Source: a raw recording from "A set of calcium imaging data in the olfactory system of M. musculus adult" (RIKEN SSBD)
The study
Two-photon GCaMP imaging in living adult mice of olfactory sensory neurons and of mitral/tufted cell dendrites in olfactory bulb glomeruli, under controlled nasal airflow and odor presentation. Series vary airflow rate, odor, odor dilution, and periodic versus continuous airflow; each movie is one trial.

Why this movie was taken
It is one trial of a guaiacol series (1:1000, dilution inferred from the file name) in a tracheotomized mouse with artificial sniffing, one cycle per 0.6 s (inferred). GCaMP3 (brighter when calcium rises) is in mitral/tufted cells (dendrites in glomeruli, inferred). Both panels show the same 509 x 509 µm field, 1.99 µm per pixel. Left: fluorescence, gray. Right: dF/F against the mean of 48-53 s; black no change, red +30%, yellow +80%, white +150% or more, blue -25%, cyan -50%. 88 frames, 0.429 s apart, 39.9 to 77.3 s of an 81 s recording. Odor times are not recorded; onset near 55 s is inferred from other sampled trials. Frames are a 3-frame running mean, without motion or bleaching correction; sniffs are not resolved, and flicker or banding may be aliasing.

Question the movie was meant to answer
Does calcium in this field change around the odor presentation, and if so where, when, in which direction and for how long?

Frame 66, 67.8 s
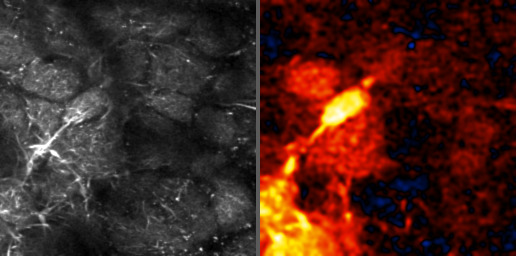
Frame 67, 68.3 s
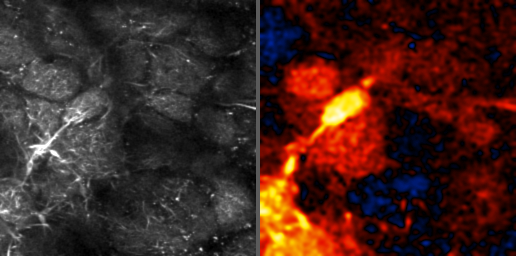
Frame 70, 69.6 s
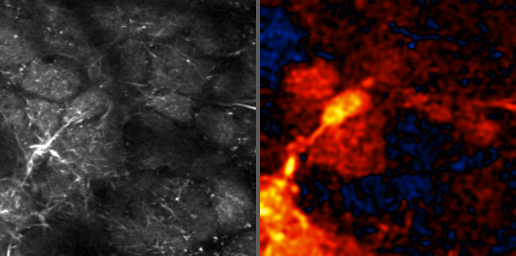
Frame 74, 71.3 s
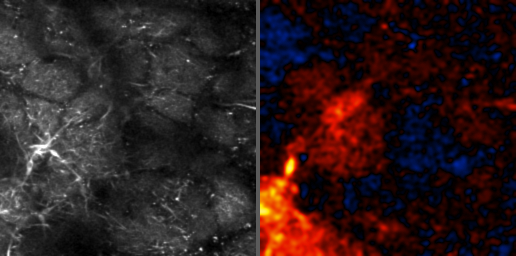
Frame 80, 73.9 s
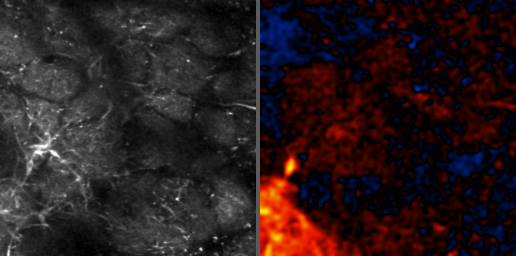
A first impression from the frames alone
An aftereffect of more than 10 s with a sharp border, confined to one dim territory. Frames: during the odor the edge neuropil and the lower dendrites rise together and look like one active area. When drive falls (67.0-67.8 s) the lower dendrites drop to about +20%, while the edge neuropil and short process stay high behind a clear oblique border. The neuropil declines from about +46% to +35%, nearly levels off, and is still about +30% at 77.3 s. Knowledge: GCaMP3 should clear within a second or two, as the small oval does here. Inference: this glomerulus may hold a self-sustained or bistable dendritic state, or its receptors may keep being driven by retained odor. The plateau fits simple washout less well than a steady exponential would. The neuropil is dim at rest, so its percentages are sensitive to offset and focus.

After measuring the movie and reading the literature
One bulb territory stays lit after odor
In one trial, after guaiacol apparently ends, calcium in a lower-left patch of a mouse olfactory bulb field fades slowly over more than 10 seconds, while most neighbouring areas that were equally active just beforehand return near rest within about 2 seconds.

What cannot be tested comes first: this is one trial, with no repeat, blank, varied odor duration or sensory-axon movie, and odor times are inferred. The cause of what follows is therefore untested.

During guaiacol, the lower-left edge neuropil, a short bright process leading to it, neighbouring dendrites and a large glomerulus to the right light up together. When the odor apparently ends near 67 s they separate. The side dendrites fall from +77% to +6% within 1.3 s; upper edge neuropil and process are still +30% and +43% at 77.3 s. On an unbiased grid, 129 tiles were strongly active just before offset. Thirteen kept at least 40% of that signal ten seconds later, 12 of them lower-left, and the gray panel agreed for all 13. Absolute brightness, free of the offset problem, shows 61-63% retained in upper edge and process against 5% in side dendrites. Drift is at most 0.15 pixel and texture is preserved. Three-frame averaging spans about 1.3 s and cannot make the tail.

The proposed self-sustained state does not survive. Of 21 tiles still at least 20% active at the end, 19 were falling faster than any of 147 pre-odor comparisons, including all eight in the dim wedge that looked level. Upper edge and process decay with a time constant near 12 s; the upper edge was already falling similarly during the odor. Contrary evidence is that the whole-wedge trace, and the central glomerulus, prefer an exponential with a constant. The wedge is nearly reproduced by mixing slow and fast neighbours, so a small level component is unproven, not excluded. Confinement and sharpness were also overstated: the border is graded and central tiles retain up to 0.42.

The best reading is a glomerular unit, cut by the frame edge, whose drive or excitability outlasts the odor. Strong response alone does not explain it, since seven equally clipped tiles elsewhere retained at most 0.07; yet three of 14 clipped lower-left tiles also cleared. Slow calcium removal peculiar to these cells remains a live rival, and lingering odor cannot be separated from prolonged mitral/tufted activity.

The nearest paper opened reports mitral-cell excitation outlasting sensory input under artificial inhalation (PMC6597857). Another reports seconds-long post-odor patterns, inverted rather than sustained (PMC13066794). The source paper could not be read. What remains is one clear example of a known kind.

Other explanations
(a) Slow calcium buffering or extrusion, or indicator saturation, in these particular cells without continued activity; about 25%. For: smooth exponential-like decay; true peaks are hidden by clipping. Against: strongly clipped tiles elsewhere clear; retention does not correlate with clipping, baseline brightness or size of rise at 67 s (Spearman 0.12, 0.04, 0.16; 0.20 with dF/F at 67 s, p 0.02). Cell-specific expression is not excluded.
(b) Self-sustained or bistable dendritic state; about 5%. For: whole-wedge constant-model preference. Against: 19 of 21 persistent tiles still falling beyond the pre-odor range, including all 8 wedge tiles; no switch seen. Only a partly mixed level component remains possible.
(c) Focus or position shift; about 4%. For: a step up to 0.15 px around odor end. Against: adjacent regions at 0-5%, texture preserved. No z-stack, so depth shift is not directly testable.
(d) Offset inflation or out-of-focus light as sole cause; about 3%. Absolute rise confirms the tail, but blur probably mixes slow and fast tissue in the wedge: a dark hole there has the same trace.
(e) Scan or baseline drift; about 3%. Quiet field +1 to +3%.

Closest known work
Nearest opened: PMC6597857. Artificial inhalation, two-photon; excitatory mitral-cell responses outlast any sensory input, often beyond the 4 s between inhalations; intrinsic properties or external tufted drive proposed. Same: prolonged mitral/tufted calcium under artificial inhalation. Differs: single inhalations, newer indicators. What is left as new: only this example of a 12 s tail beside areas that clear.
PMC13066794 (opened): awake GCaMP6f mitral/tufted dendrites; post-odor patterns persist for seconds, but inverted relative to the odor response; here an excited area stays excited.
PMC3578271 (opened): juxtaglomerular OFF responses beginning at offset; different cells.
PMC3610170 (opened): GCaMP2, anesthetized and awake; no such tail in passages read.
PMC4585128 (opened): habituation after 30 s odor; passages read do not cover decay.
PMC9352350 (opened) and PMC8127944 (opened): no relevant passage found.
PMC12044044 (abstract only): long-lasting feedforward excitation by tufted cells.
PMC3761593 (recalled as Patterson et al. 2013, odor afterimage; not in the collection): most relevant unread lead.

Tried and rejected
Against my reading or inconclusive: wedge and centre prefer exponential+constant (dAIC 23 and 21.5); the wedge is fitted slightly better by a constant (R2 0.992) than by mixing upper-edge and dendrite traces (0.974); centre glomerulus tiles retain up to 0.42 and 3 of 14 strongly clipped lower-left tiles do not persist; pre-odor co-fluctuation of neuropil and process was uninformative (r 0.10).
Rejected: repeated frames, large drift, texture loss; offset inflation as sole cause; response strength or brightness as predictor of retention; a flat end.
First colour decode had the wrong blue anchor, redone; its mask uses positive values only.
Processing: the 3-frame mean (about 1.3 s) blurs offset times and can slow the fastest decays slightly, but cannot create a 10 s tail beside fast neighbours. dF/F colour clipping hides peaks but not the unclipped tail. The excerpt starts at 39.9 s and ends at 77.3 s of 81 s, so full recovery is unseen. No bleaching or motion correction; bleaching would lower, not raise, the tail. Search budget ran out.

